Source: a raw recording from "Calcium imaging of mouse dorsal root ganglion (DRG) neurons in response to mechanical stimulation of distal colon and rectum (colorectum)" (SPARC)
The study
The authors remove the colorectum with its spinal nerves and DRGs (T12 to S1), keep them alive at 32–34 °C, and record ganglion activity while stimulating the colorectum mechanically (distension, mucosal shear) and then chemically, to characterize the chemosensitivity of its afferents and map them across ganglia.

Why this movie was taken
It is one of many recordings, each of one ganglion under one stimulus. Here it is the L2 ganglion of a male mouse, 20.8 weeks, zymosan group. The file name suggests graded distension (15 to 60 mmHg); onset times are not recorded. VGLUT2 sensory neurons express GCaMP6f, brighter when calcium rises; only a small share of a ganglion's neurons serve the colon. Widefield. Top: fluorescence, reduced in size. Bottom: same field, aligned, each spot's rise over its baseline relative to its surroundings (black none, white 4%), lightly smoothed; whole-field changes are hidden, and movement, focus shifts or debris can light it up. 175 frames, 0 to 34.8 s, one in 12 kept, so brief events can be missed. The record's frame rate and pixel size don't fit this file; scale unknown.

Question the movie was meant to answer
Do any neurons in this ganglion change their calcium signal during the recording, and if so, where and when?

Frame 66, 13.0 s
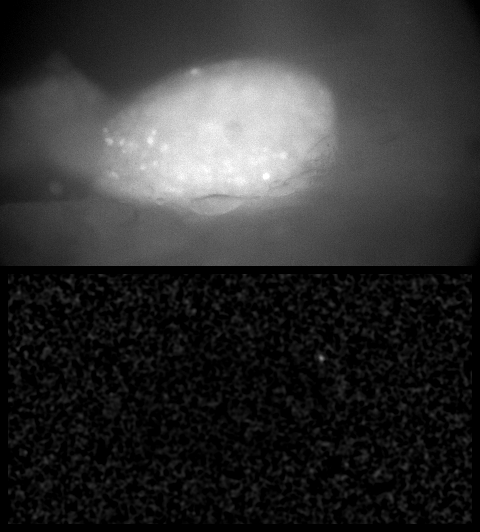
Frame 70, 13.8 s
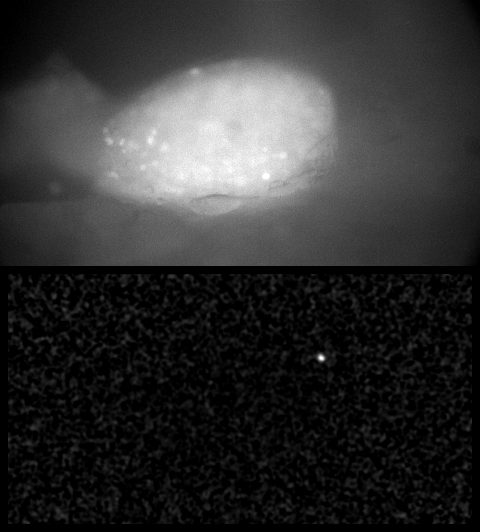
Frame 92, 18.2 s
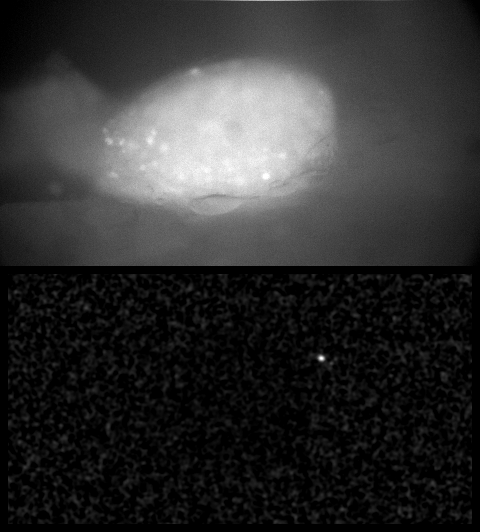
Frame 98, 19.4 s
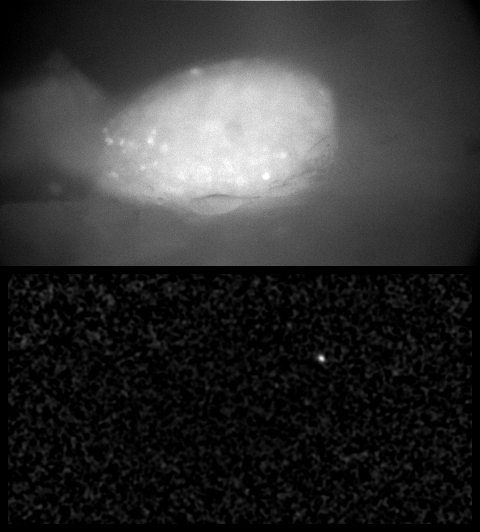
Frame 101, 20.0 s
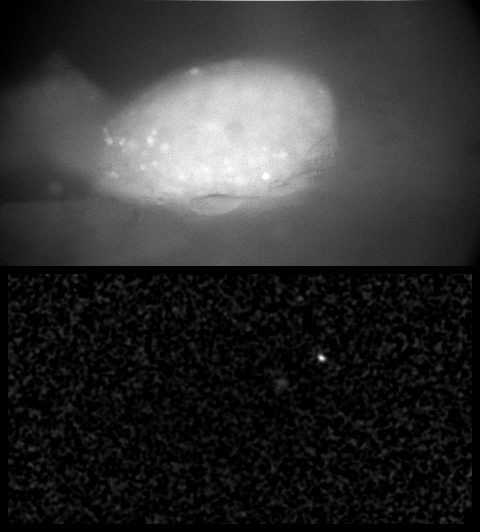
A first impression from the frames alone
One neuron holds a calcium plateau for about 22 s, losing only a fifth, although it cleared its earlier rise in about 2.5 s. The compact spot stays in one place at every shown moment from 13.0 s to the end. By the notes' measurements it sags from about 9% to 7.3% above rest. Fast early clearance makes continued spiking the simplest cause: a slowly adapting afferent or tonic spontaneous discharge. An alternative the notes hardly weigh is that a large calcium load changes the clearance. Mitochondria in DRG neurons are known to take up calcium during strong trains and release it slowly, holding a plateau after spiking stops. The notes' mention of a roughly 10 s fall at this place in the mucosal-shear recording, much slower than 1.7 s, gives this some weight. The absence of an early drop from peak to shoulder argues against it.

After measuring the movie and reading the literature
A gut-nerve ganglion cell that stays switched on
In one recording, one cell in a mouse sensory ganglion brightened to a raised calcium level and held it for the last 22 seconds, with no drop when stretches of the gut appear to have ended, although an earlier, smaller rise in the same cell had faded within about three seconds.

First, what could not be tested: there is no valve log, spike recording, nerve block or drug for this file, and only one frame in 12 is kept. The plateau is seen; its cause is not. It rests on one event in one cell, in 1 of 6 movies and 1 of 2 distension runs of this ganglion.

The cell lies just inside the blunt end of the L2 ganglion. It brightens by about 2% at 6.0 s and by about 5% at 9.4 s, the latter fading with a time constant of 1.75 s. At 12.6 s it rises again to about 9% and holds, losing about 17% by the end. None of 400 blank sites exceeded 0.4% in the same window. The bottom panel clips and could fake flatness, but the as-deposited top panel shows the same plateau, and movement, focus and camera saturation do not explain it. The first reader's observation stands.

Stimulus timing can be partly recovered. With the cell masked out, the ganglion shifts sideways in four blocks of about 5 s, matching the laboratory's published four 5-s pressure steps. I infer that these are the distensions. If so, the plateau does not follow pressure: in the two gaps and after the last release it departs from its slow sag by no more than 0.2%, whereas a pressure-following signal with this cell's own decay would have fallen by 1.6 to 4.6% on average. The slowly adapting version of the first reader's account is therefore unlikely.

Several measurements limit what replaces it. Two of three rises start near an inferred step, but shifting the step train gives that match 6% of the time, so distension is not shown to be the trigger. In the second distension run the site answers 0 of 4 steps, though at another focus. In both shear runs activity at the site precedes the inferred flow onset, which suits spontaneous or outlasting discharge; I put ongoing firing at about 60%. Against it, the plateau is nearly as quiet as rest: simulated irregular firing wanders far more, and only near-regular firing at about three per second or more fits. Slow calcium release from mitochondria or stores would look this smooth and keeps about 25%, although it needs a time constant near a minute or more and lacks the expected early drop.

The texts examined for the source report nothing like it, and the paper's mice appear to be other animals. The nearest opened paper shows ongoing activity in inflamed-paw ganglia, proved by nerve block. New here is one smooth hold, in one zymosan-group mouse; no link to inflammation or to colon innervation is shown. The full-rate stack with its valve log, then nerve block during a plateau, would decide.

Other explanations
1. Slow clearance or a non-spiking calcium hold (mitochondria, stores, store-operated entry), about 25%. FOR: smoothness; no change at later steps. AGAINST: no peak-to-shoulder drop; it would need a time constant of about 60 s or longer (tau 20 s is 6 standard errors off after the last release, 60 s is 2.4 off), whereas the same site fell with 4.45 s in Lyr1_3s. That test assumes entry stopped at release. Not excluded, because clearance may depend on load.
2. Slowly adapting afferent following pressure, about 5%. AGAINST: both gaps and the post-release period. Survives if the shift blocks are not the pressure steps, or if pressure stayed in the gut after the valve closed.
3. Damaged or dying cell, about 5%. AGAINST: in Lyr1_3s the site falls to the same soma/ring level as before the plateau (1.036-1.043 against 1.035-1.039), but run order is unknown.
4. Movement, focus, dust or processing, about 2%. AGAINST: checks.
Remaining about 3%: something not listed.

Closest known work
Nearest opened: PMC11017743 (opened in part): spontaneous GCaMP6s activity in L4 DRG after paw inflammation, about 92% of transients blocked by nerve lidocaine. Same: ongoing DRG activity seen by calcium. Differs: in vivo, paw, transients, and it has the block test missing here. What is left as new is only this one case: a smooth 22 s hold in an L2 soma of a colorectum preparation that ignores inferred releases.
PMC6513768 (opened in part): same preparation type and sensor, L5-S1; fluorescence usually returns in 1-2 s and spikes fuse above about 4 Hz; no response outlasting release in passages read.
PMC7991386 (opened): same lab and protocol; about 5 Hz maximum for colorectal afferents.
PMC3791392 (opened in part): maintained stretch gives maintained discharge in rectal endings; stretch not released in the passages read.
PMC6709205 (opened in part): trains over 50 spikes can put a plateau on the decay of DRG GCaMP6s transients, in parvalbumin neurons.
PMC4118315 (not opened; abstract opening): store-operated entry and prolonged calcium in nociceptors.
PMC5106201 and PMC5117853 (word-searched): nothing usable. Mitochondrial plateaus in DRG neurons are background knowledge; searches 18 and 27 found no open paper testing them.

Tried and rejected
- Distension as proven trigger: circular-shift test gives 6%, and Lyr2_2d is flat. Dropped as a claim.
- Lyr1 and Lyr2 as simultaneous planes: step times differ (6.4 vs 9.2 s), so separate runs.
- Bottom panel for plateau shape: it clips.
- Absence in Lyr2_2d as strong evidence: focus differs (fine-structure correlation 0.69 between layers, 0.99 within one). The blurred site shows in Lyr2_3s at that focus, so absence counts somewhat, but a different cell at another depth is possible.
- T13 as a clean timing control: only some of its edges (6.0, 12.2, 18.8-23.6, 25-30 s) match the protocol.
- Plateaus in T13 and 20200328 L2: none like this.
- Resolving spikes: 5 Hz sampling and 0.54% noise do not allow it. Recording order of the L2 runs: not established.

